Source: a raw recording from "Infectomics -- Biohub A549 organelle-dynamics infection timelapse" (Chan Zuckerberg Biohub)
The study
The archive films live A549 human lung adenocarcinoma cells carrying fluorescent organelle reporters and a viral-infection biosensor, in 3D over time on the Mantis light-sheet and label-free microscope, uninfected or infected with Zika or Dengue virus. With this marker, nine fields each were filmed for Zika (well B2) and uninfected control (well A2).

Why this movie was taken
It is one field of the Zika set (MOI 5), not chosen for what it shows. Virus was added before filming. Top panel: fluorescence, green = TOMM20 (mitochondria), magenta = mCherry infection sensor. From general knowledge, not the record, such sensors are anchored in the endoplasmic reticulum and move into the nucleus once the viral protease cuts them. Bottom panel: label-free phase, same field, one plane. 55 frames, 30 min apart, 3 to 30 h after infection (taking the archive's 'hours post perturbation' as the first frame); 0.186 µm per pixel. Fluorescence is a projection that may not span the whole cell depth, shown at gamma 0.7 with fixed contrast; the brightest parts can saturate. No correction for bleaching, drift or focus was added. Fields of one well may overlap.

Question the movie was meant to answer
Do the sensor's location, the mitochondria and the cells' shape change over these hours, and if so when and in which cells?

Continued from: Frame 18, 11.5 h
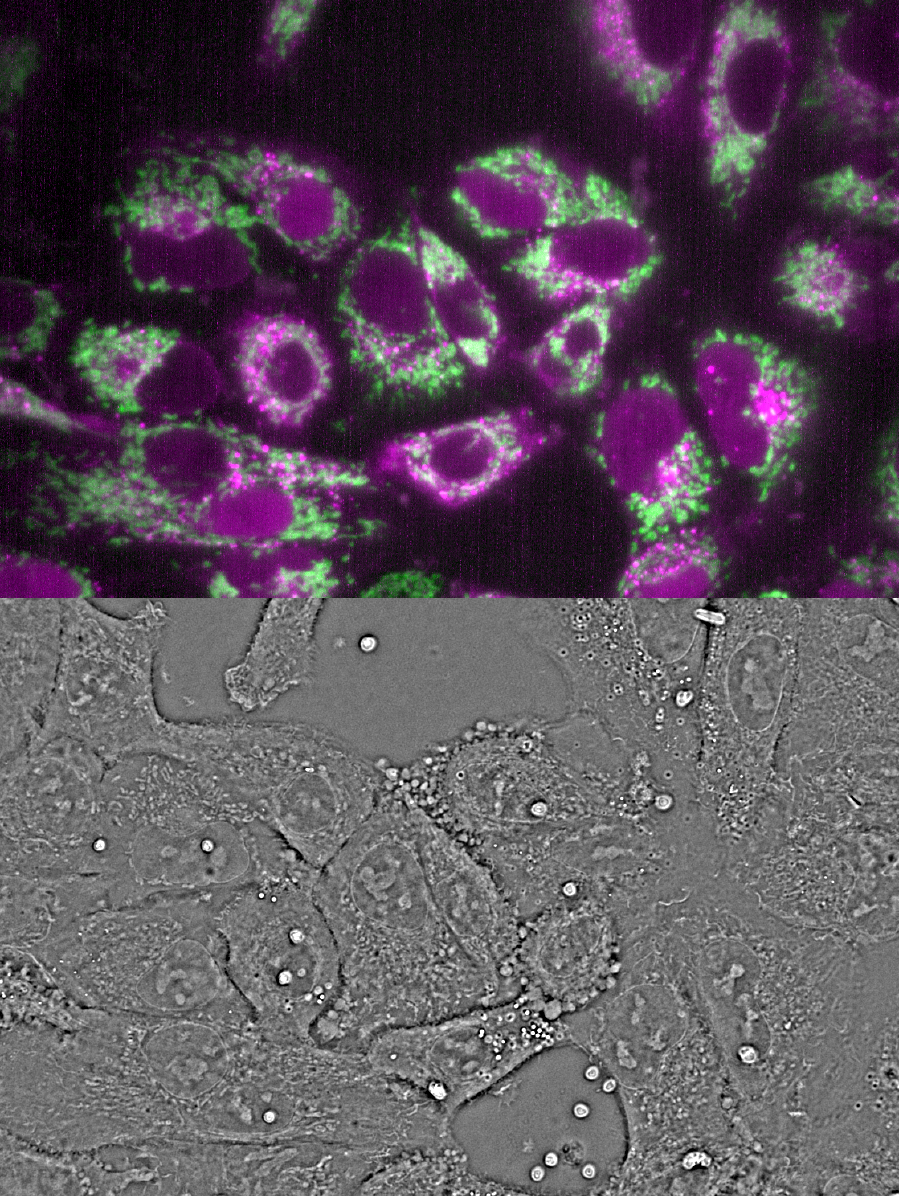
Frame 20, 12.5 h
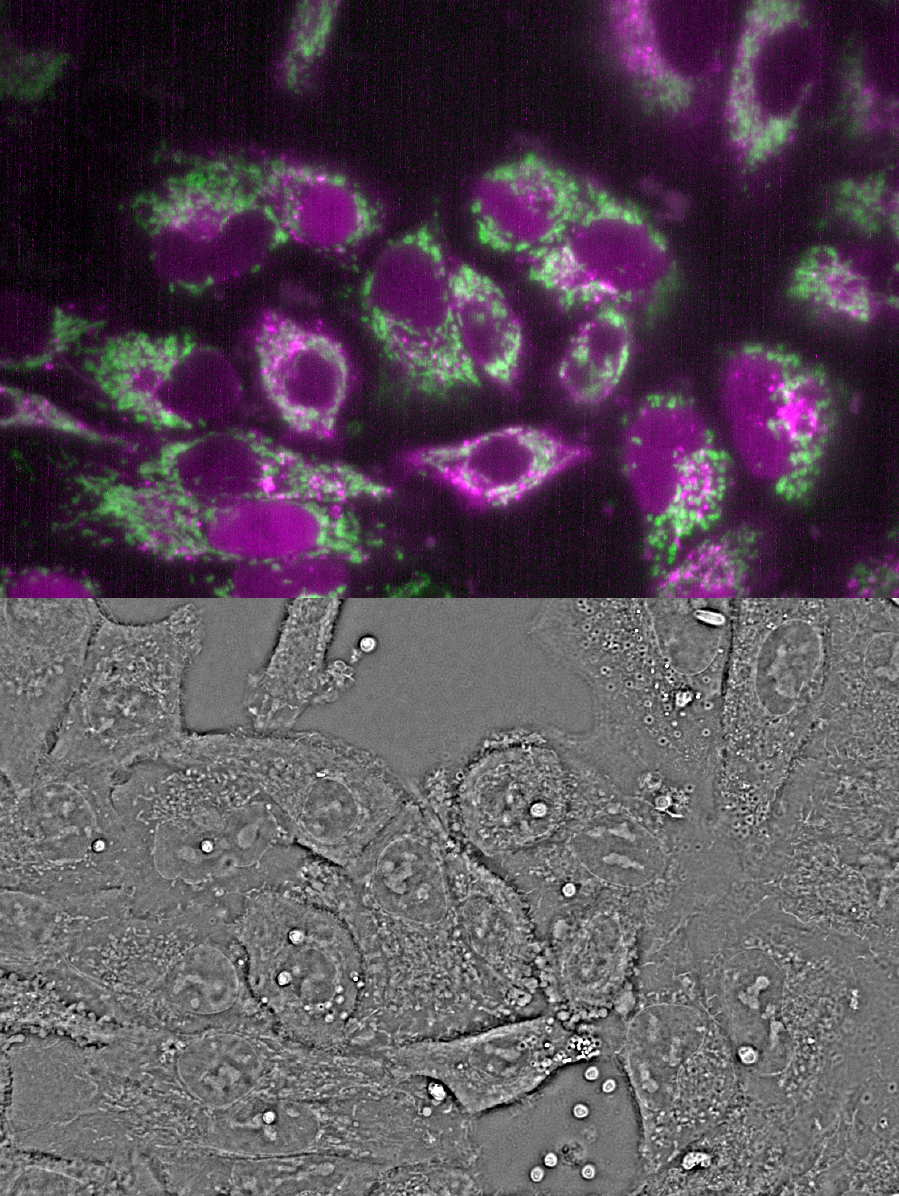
Sensor release looks more likely in the lower spindle-shaped cell left of the lower gap. Its nucleus is evenly filled with mCherry, more brightly at 12.5 h than at 11.5 h, and now outshines most of its cytoplasm. Its immediate neighbour's nucleus stays dim, so focus alone explains this poorly; NS2B-NS3 cleavage is the favoured reading, though unproven. A cell left of the upper gap has a similarly bright nucleus. Both sensor-bright daughters keep nuclei darker than their rims, so abundant sensor alone does not fill a nucleus. The large pair right of the lower gap changes little; the right-hand nucleus remains indented by its sensor mass, and short, rounded mitochondria persist.

The blebbing upper-gap cell contracts progressively into a compact dome, and mitochondria and sensor puncta move over its nucleus. Its nuclear outline and nucleoli persist, so it may be approaching mitosis, but cortical stress remains possible. The fourth division's beaded daughter still blebs, while its wedge-shaped sister broadens and its packed mitochondria disperse.

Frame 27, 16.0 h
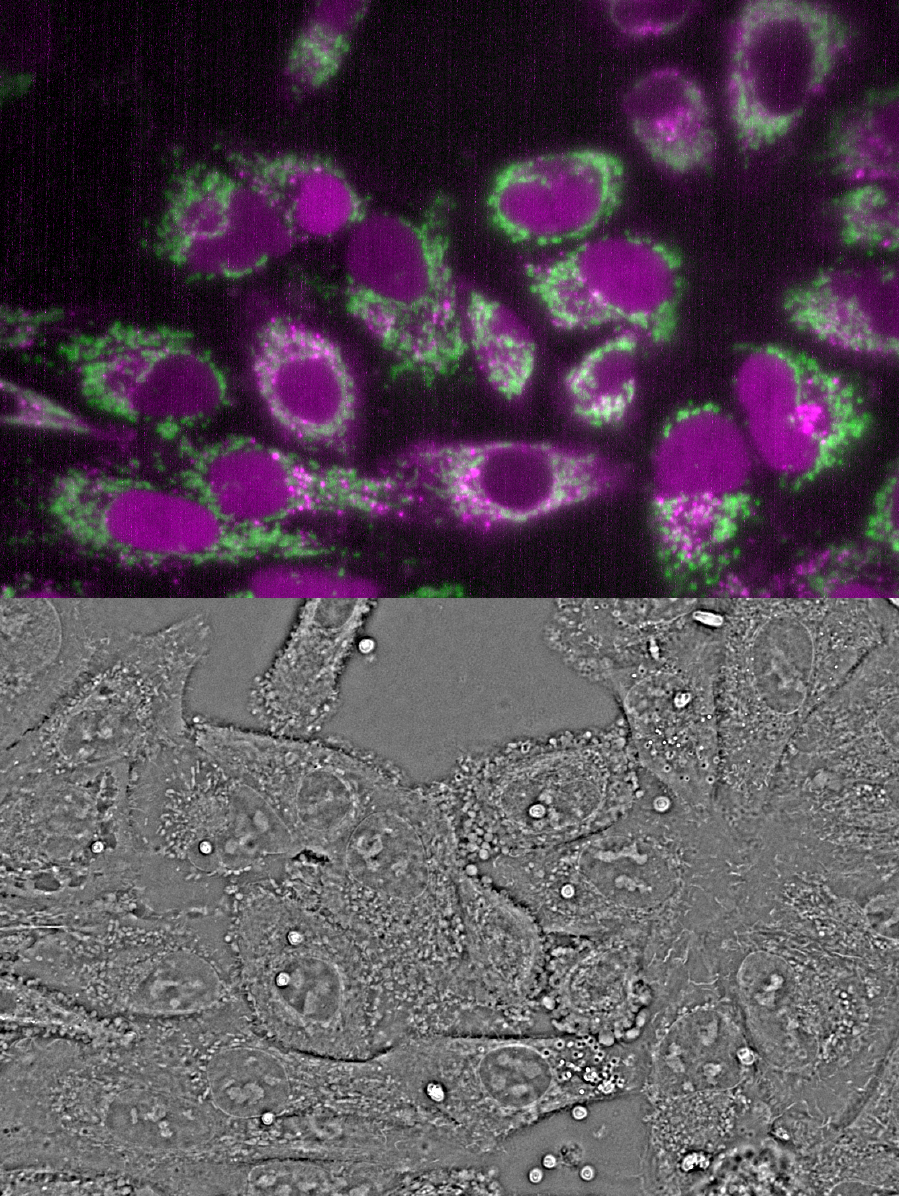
Nuclear sensor now builds in more cells, strengthening the case for NS2B-NS3 cleavage. Smooth mCherry persists in the lower spindle-shaped cell, and by 16.0 h it also fills its neighbour's nucleus, dim at 12.5 h. The upper-gap pair and the large pair beside the lower gap have evenly filled nuclei too. The sensor-bright daughters' nuclei stay dimmer than their rims, one with rising haze.

The first probable death comes at the lower edge of the field. A cell below the large pair, still spread at 13.5 h, bursts into refractile blebs by 14.0 to 14.5 h and its TOMM20 network breaks up. The remains shrink without visible daughters, which favours death over mitosis. Its nucleus is cut by the field edge, so prior sensor release cannot be scored.

A cell left of the upper gap draws its mitochondria into a ring around a zone beside its nucleus, possibly a replication compartment.

The upper-gap blebbing cell did not divide, so my mitosis suggestion was wrong: it respread from 13.0 h, with mitochondria ringing its nucleus while blebs persist. Across that gap, another cell divides by 15.5 h, leaving two compact daughters with dim nuclei. The fourth division's beaded daughter still blebs.

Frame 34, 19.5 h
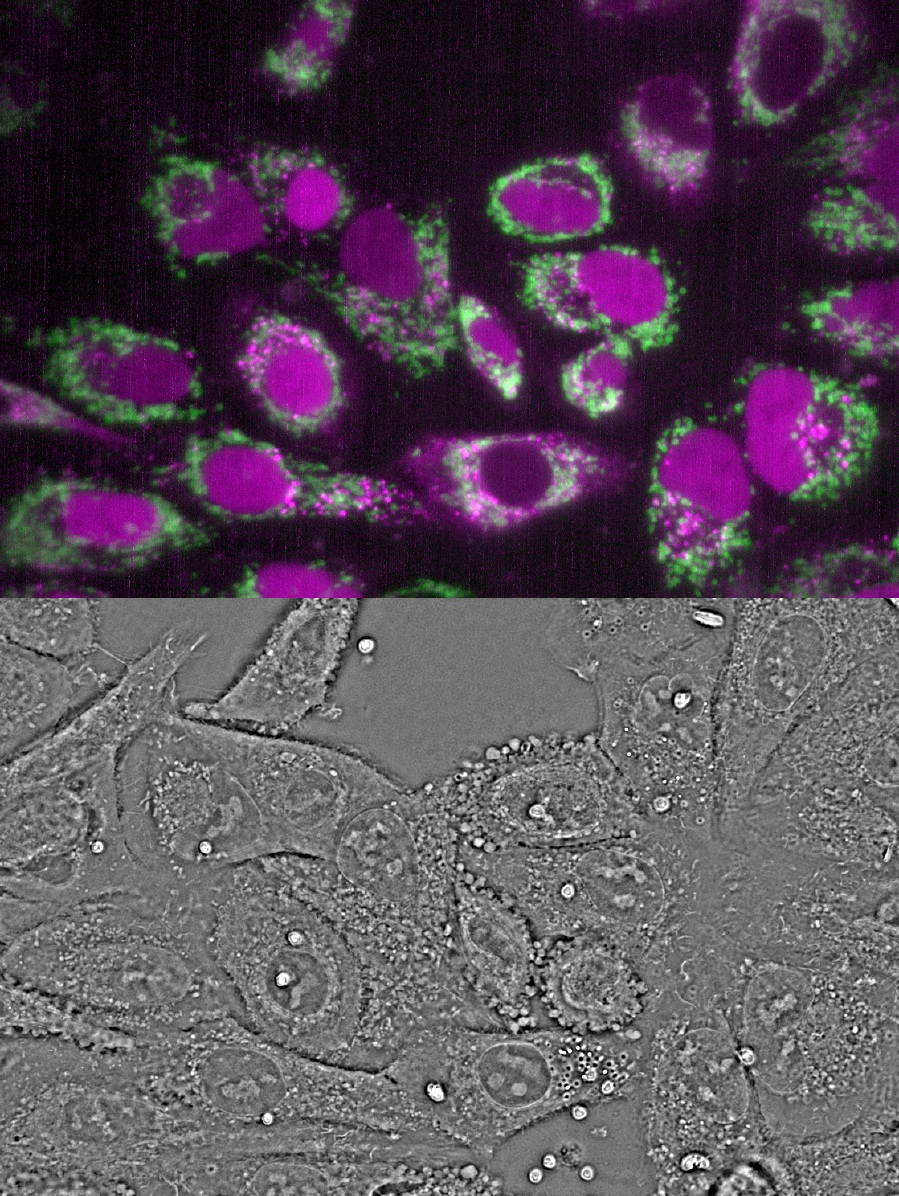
The clearest evidence yet for NS2B-NS3 cleavage comes from the two sensor-bright sisters, which now diverge. The daughter away from the lower gap held a nucleus dimmer than its rim at 16.0 h. mCherry then climbs inside it, is clearly strong by 18.0 h, and by 19.5 h matches or exceeds the rim while the diffuse rim fades to puncta. This suggests that ER-held sensor has been released and imported. The gap-side sister inherited similar sensor but keeps its nucleus at about a third of its rim throughout, so expression level and a field-wide focus change explain this poorly. It may be uninfected or simply slower.

Nuclei filled earlier stay filled, and clearings now form beside some of them. In the indented cell, the compact sensor mass loosens into puncta across a rounded juxtanuclear zone. In the blebbing upper-gap cell, the nucleus that filled its mitochondrial ring at 16.0 h is flattened to one side by about 18.5 h, under an arch of mitochondria. Zika replication compartments converge beside the nucleus in other cells [PMC10754076], but a dispersing Golgi or lysosome cluster is also possible.

The fourth division's second daughter now blebs like its sister, and both small nuclei show sensor. Mitochondria persist in both, and no cell visibly dies or divides.

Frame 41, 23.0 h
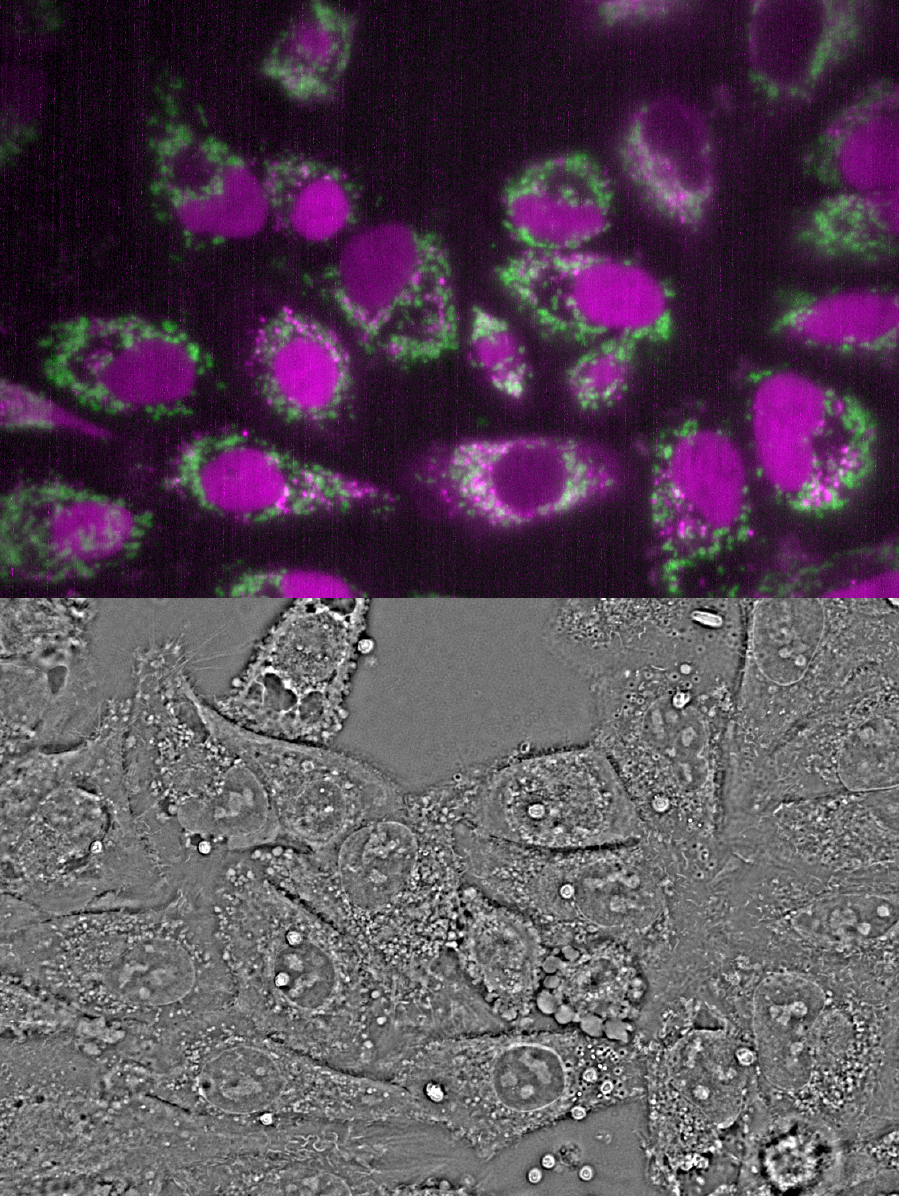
Infected-looking cells increasingly organise their cytoplasm around a compartment beside the nucleus. In the indented cell, mitochondria and sensor puncta are pushed to the rim of a rounded zone that still presses into the sensor-filled nucleus. The upper-gap cell keeps its nucleus flattened against one side as the mitochondria-rimmed zone widens and its blebs subside. Left of the upper gap, a ring of mitochondria encloses a growing clear zone that indents the neighbouring filled nucleus, and a similar clearing opens below the nucleus of a central cell. In other cells Zika builds such juxtanuclear replication compartments, but no viral marker confirms that here.

The gap-side sensor-bright sister still has a nucleus at less than half of its rim's sensor signal, while its sibling stays filled.

Vacuoles appear by 22.0 h in the cell protruding into the upper gap and persist; a row in a neighbour's gap-facing edge, present by 21.5 h, is gone by 23.0 h. Macropinocytosis or ER swelling could produce these. One small fourth-division daughter's blebs balloon, suggesting worsening cortical stress, but its TOMM20 persists, so death is not established.

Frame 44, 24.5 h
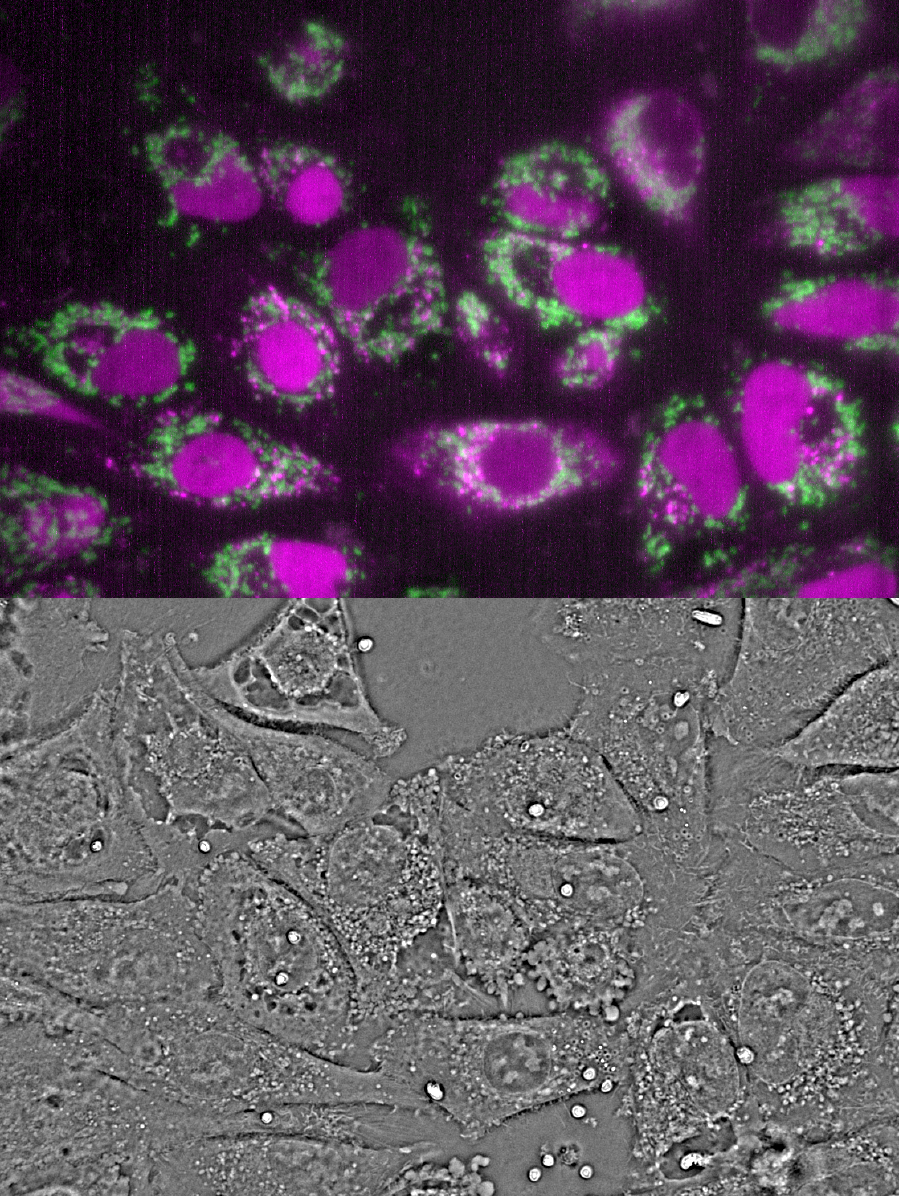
Large fluid-filled spaces now expand in several cells, most dramatically in the one protruding into the upper gap. Its vacuoles enlarge and probably merge by 23.5 h, and by 24.5 h only thin strands of cytoplasm join its organelle-ringed nucleus to a contracted, triangular margin. Smaller clear spaces open at the lower edge of the upper-gap cell beside it and around the left cell of the large pair, and the sensor-filled central cell starts to pull its body in from its margin, leaving gaps beside it. In other cells Zika drives ER-derived, paraptosis-like vacuolation [PMC6971992]; macropinocytosis remains possible, and TOMM20 rules out neither.

Juxtanuclear clearing also sharpens: the cell below the former blebbing upper-gap cell develops a mitochondria-rimmed hollow beside its sensor-filled nucleus, and mitochondria still surround the other candidates' compartments.

The gap-side sister's nucleus is still darker than its rim, but the difference narrows: nuclear sensor goes from under half of the rim at 23.0 h to about two thirds at 24.5 h, possibly the start of release. The fourth division's ballooned blebs shrink back to smaller beads, so that surge was reversible, yet the left daughter's nuclear sensor fades, through defocus or perhaps declining integrity.

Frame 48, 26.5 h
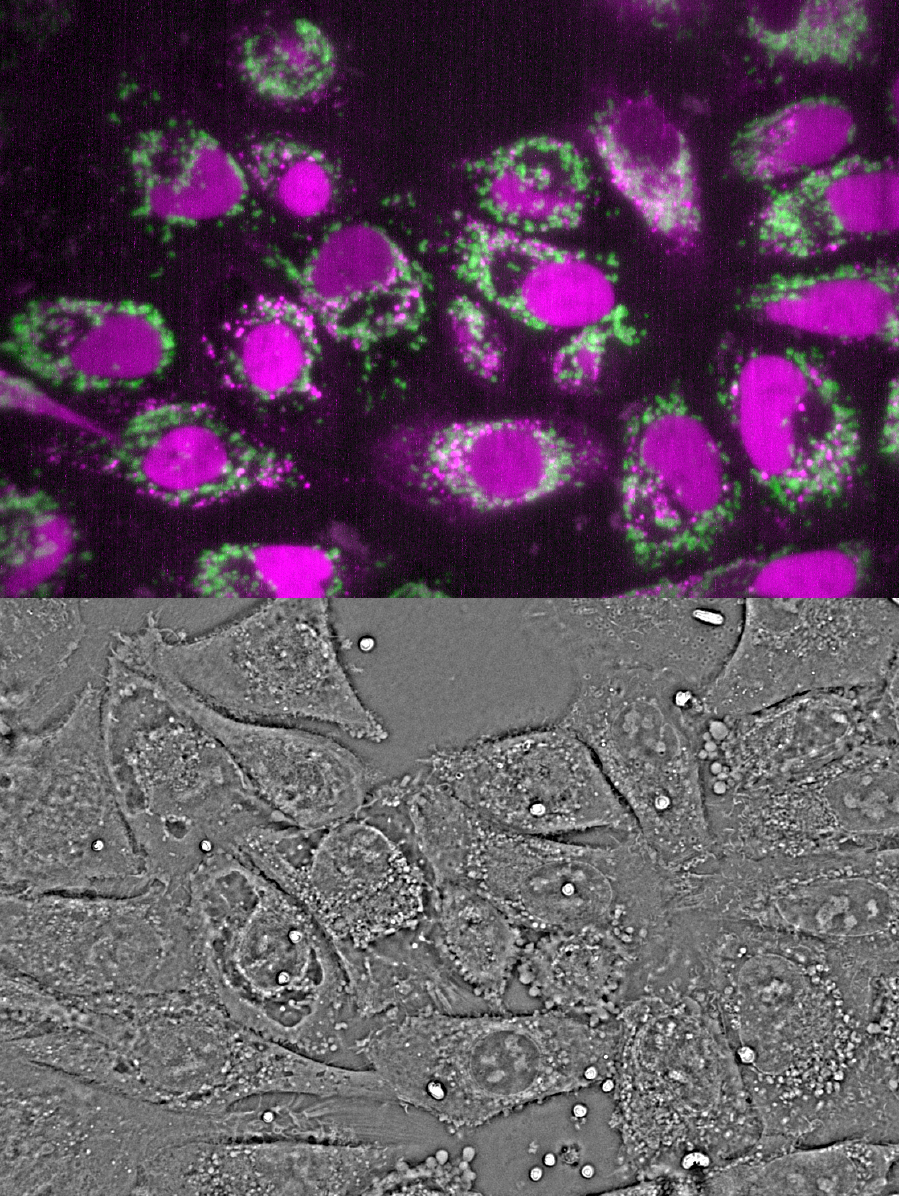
The gap-side sensor-bright sister now completes release of its sensor, about 7 h after its sibling. Nuclear mCherry has climbed against the rim since about 24 h, and by 26.5 h the two are equal while the diffuse perinuclear signal thins into puncta, as expected if NS2B-NS3 cuts the ER-held pool. The gap between the sisters is therefore a delay, from slower or later infection. A cell at the upper gap's right side still keeps its nucleus dark.

Sensor release does not block division. At the right edge a cell with a filled nucleus rounds up at 25.0 h and its nuclear mCherry disperses; by 25.5 h a compact body re-emerges, and by 26.0 to 26.5 h it is respreading with a nucleus filled again. It has probably passed through mitosis, although its sister would lie outside the field.

Vacuolation proves reversible: the upper-gap cell's large spaces shrink by 25.5 h and have gone by 26.5 h, leaving a broad, continuous cytoplasm. Fluid uptake and drainage, as in macropinocytosis, now fits it better than terminal paraptosis. Meanwhile vacuoles merge around the filled nucleus of the other sensor-bright sister, and the central cell beside it retracts further. The left cell of the large pair closes its surrounding spaces, and mitochondria encircle its sensor puncta.

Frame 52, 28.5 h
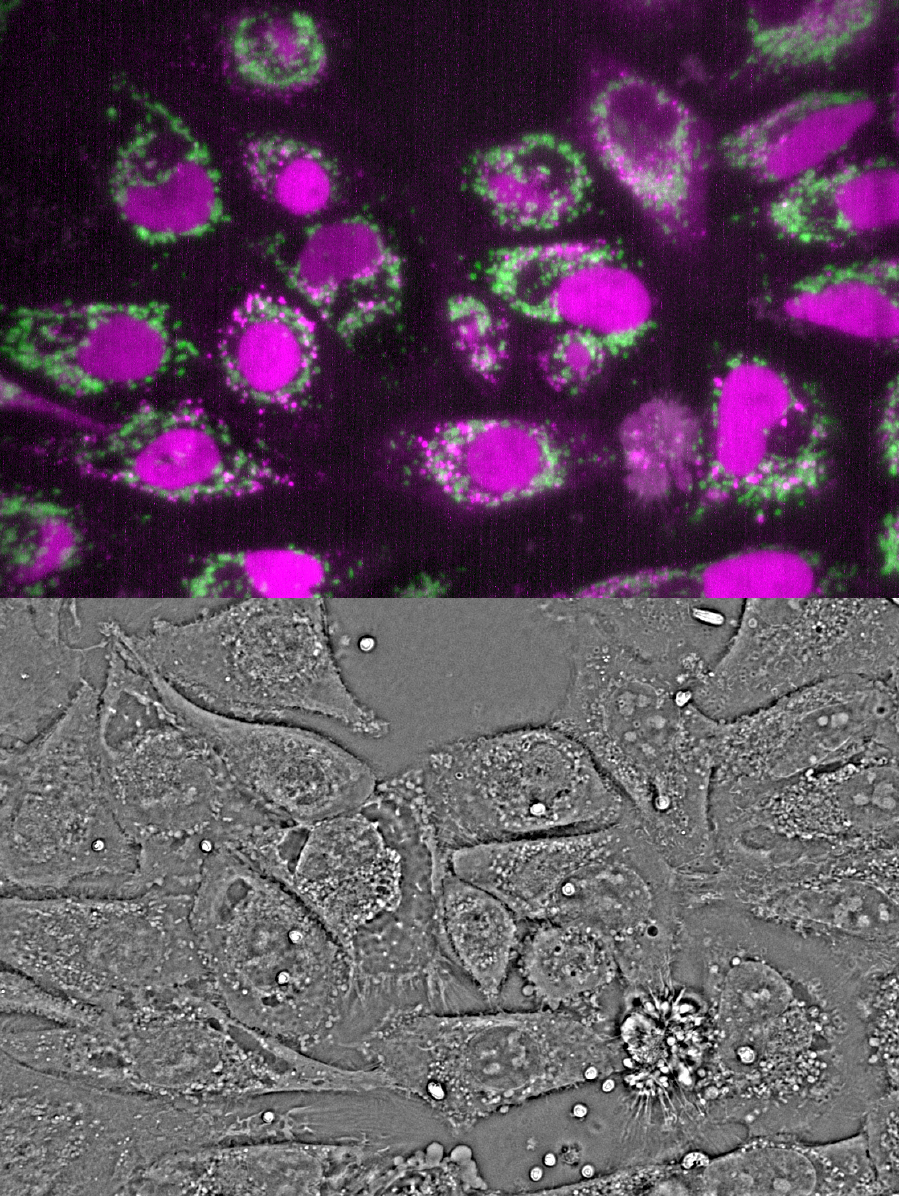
The left cell of the large pair dies, following the probable death at the field's lower edge near 14 h, and the collapse takes about an hour. At 26.5 h it is still spread, with a sensor-filled nucleus. By 27.0 h it has contracted into a sharp-edged body, its mitochondria drawn into a shell around the nucleus and juxtanuclear puncta. By 27.5 h it bursts into blebs on retraction fibres. Its nucleus is no longer distinct, sensor spreads into the blebs, and TOMM20 loses its threads and becomes diffuse. No daughters form by 28.5 h, excluding normal mitosis. Shrinkage with violent blebbing suggests apoptosis, probably caspase-driven actomyosin contraction, but without a caspase or membrane-integrity marker a lytic form remains possible. Prior nuclear sensor makes infection a likely cause.

Its indented partner survives with its mitochondria-rimmed clearing, so sensor release does not mean imminent death. The vacuoles around the sensor-bright sister away from the lower gap largely collapse while its nucleus stays filled, whereas the central cell beside it keeps withdrawing into a compact, beaded body. The fourth-division daughters become smoother-edged. The cell right of the upper gap still excludes sensor from its nucleus.

